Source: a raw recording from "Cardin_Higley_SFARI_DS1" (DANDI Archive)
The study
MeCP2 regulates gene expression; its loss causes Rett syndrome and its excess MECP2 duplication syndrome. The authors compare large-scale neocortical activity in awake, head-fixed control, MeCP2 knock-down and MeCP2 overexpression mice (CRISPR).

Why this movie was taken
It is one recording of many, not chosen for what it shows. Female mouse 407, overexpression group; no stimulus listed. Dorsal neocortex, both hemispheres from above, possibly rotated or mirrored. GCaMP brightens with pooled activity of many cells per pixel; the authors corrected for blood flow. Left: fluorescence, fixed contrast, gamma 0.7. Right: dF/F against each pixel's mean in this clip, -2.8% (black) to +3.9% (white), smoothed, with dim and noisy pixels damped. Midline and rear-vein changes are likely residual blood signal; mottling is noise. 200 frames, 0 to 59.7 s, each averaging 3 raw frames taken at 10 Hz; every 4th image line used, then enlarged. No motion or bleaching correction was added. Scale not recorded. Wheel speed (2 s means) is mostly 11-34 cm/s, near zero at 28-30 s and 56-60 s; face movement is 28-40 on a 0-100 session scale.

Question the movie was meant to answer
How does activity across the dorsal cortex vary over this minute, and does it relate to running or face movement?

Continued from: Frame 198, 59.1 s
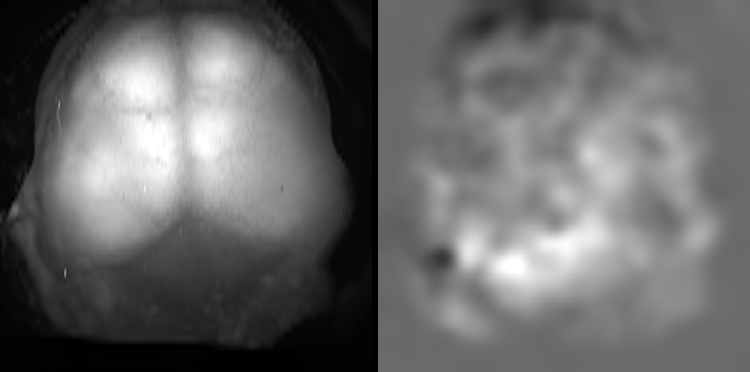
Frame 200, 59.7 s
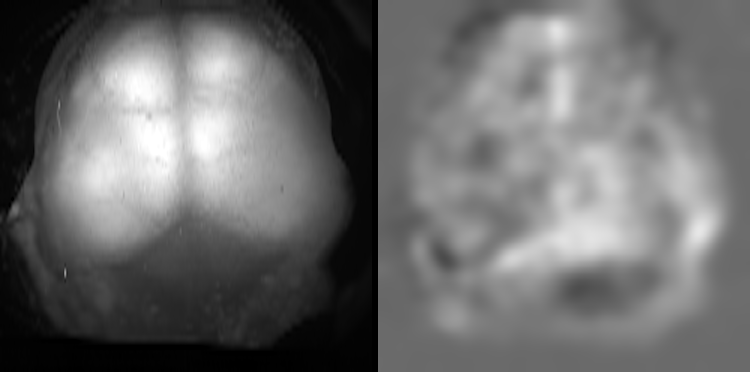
The cortex carries its rise to a peak and begins to lose it as the clip ends. At 59.4 s the two hemispheres together reach about 1.6% above their mean, the sixth broad rise, and the medial parietal or sensorimotor patch strengthens in one hemisphere. By 59.7 s the patch has partly faded, as expected when a brief burst ends and calcium is cleared. Its one-sidedness suggests local firing on top of shared drive, although it merges with the bright confluence, so blood signal may contribute. As at the first pause, a broad rise follows a sensorimotor low by less than two seconds. Here the wheel averages only 4 cm/s but face movement rises to 38, so a facial or arousal-linked drive, or the start of a run, could be behind it.

The dark frontal margin largely clears as tissue behind the cortex goes dark, roughly reversing the 6.9 and 19.8 s pattern and fitting a brain shift back toward its usual position. The narrow frontal midline brightening follows the sagittal sinus and is probably blood. A lateral rim spot also strengthens, perhaps from edge movement.

Across the minute average cortical signal follows neither wheel speed nor face movement, but all six broad rises fall in two-second windows of slow running or near stillness, averaging 18 cm/s or less.

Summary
Dorsal cortical areas are coupled through local, callosal and thalamic loops, and neuromodulators can shift their activity together. Pooled GCaMP signal in this mouse alternated between broad, brief swings and regional patterns. Near-global rises of about 1-2.6% peaked at 7.5, 9.6, 22.2-22.8, 26.1, 29.7 and 59.4 s. Most faded within one to two seconds, as expected of synchronous firing followed by calcium clearance. Broad lows came at 25.2, 28.2-28.8, 34.2-35.1, 43.5, 46.2-46.5, 55.8 and 57.6 s. Between them, areas acted more separately: frontal and lateral sensorimotor cortex rose at 16.2-16.5 s, posterolateral cortex at 27.0 s and lateral, probably whisker, cortex at 29.4 s; that lateral pair was the last to recover at 44.1 s. Frontal and posterior cortex usually moved together but opposed each other at 52.5 s. A slow decline, from about 0.9% above the clip mean in the first ten seconds to 0.7% below it at 40-50 s, lay under these swings, so late lows look deeper and early rises higher; bleaching was not corrected, so its cause is open. The venous confluence saturated during most broad rises, and the brain's margins changed too, so blood or brain movement probably enlarged many swings. Even activity-insensitive GFP shows strong widefield signals across dorsal cortex (PMC12119086). Regional patterns that departed from the sinus signal are the better evidence for neuronal activity.

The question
Partly. Activity varies as broad rises and lows lasting one to two seconds, mixed with regional patterns that are often bilateral but unequal, on a slow decline. Average cortical signal per two seconds was unrelated to wheel speed (r = -0.01) or face movement (r = 0.03). Its timing was not unrelated to running: all six broad rises fell in windows averaging 18 cm/s or less (mean 11, against 21 overall), and cortical signal fluctuated more within slower windows (r = -0.68; -0.51 without the pauses). Both pauses brought a bilateral medial sensorimotor low (28.2 and 57.6 s), followed within two seconds by a broad rise. Lows also came at ordinary running speed (25.2, 43.5, 46.5 s). This pattern was found after the fact in one minute, and movement-related blood or brain shifts could cause part of it. Face movement varied little (28-40); its two highest windows follow or contain the rises after the pauses. In recordings from a control and a knock-down mouse that changed between rest and running, average signal rose with wheel speed (r about 0.7), and this mouse, in a recording without running, still showed weaker broad swings. So near-continuous running probably hides the usual link here. One mouse per group cannot show an effect of MeCP2.

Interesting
1. The two pauses share a sequence: medial sensorimotor cortex falls about 2-2.7% on both sides, then a broad rise follows 1.5-1.8 s later (28.2 to 29.7 s; 57.6 to 59.4 s). Limb feedback may fall away before arousal returns ahead of movement. Confidence is moderate that it recurs, low about cause, since the frontal margin darkens both times. Test by averaging many stops at 10 Hz against pupil, whisker and limb video, with an activity-insensitive channel.

2. A low began in one hemisphere at 45.6 s and reached the other about 0.3 s later. Reduced firing may have spread through callosal connections or followed uneven thalamic drive. Confidence is low, from one event. Test by measuring interhemispheric lags at the full 10 Hz, then recording electrically on both sides with callosal silencing.

3. A dark frontal margin, usually with a bright band behind the cortex, recurred at 6.9, 15.6-15.9, 19.8-20.1, 27.9-29.4 and 34.2-35.1 s. Posture or straining may shift the brain or its venous pressure. A simple sideways or front-to-back displacement explains little of the pattern, so axial movement or venous change is likelier. Confidence is moderate that this is not neuronal, but low about its cause. Test with a calcium-insensitive channel, focus tracking, and body video or abdominal muscle recording.

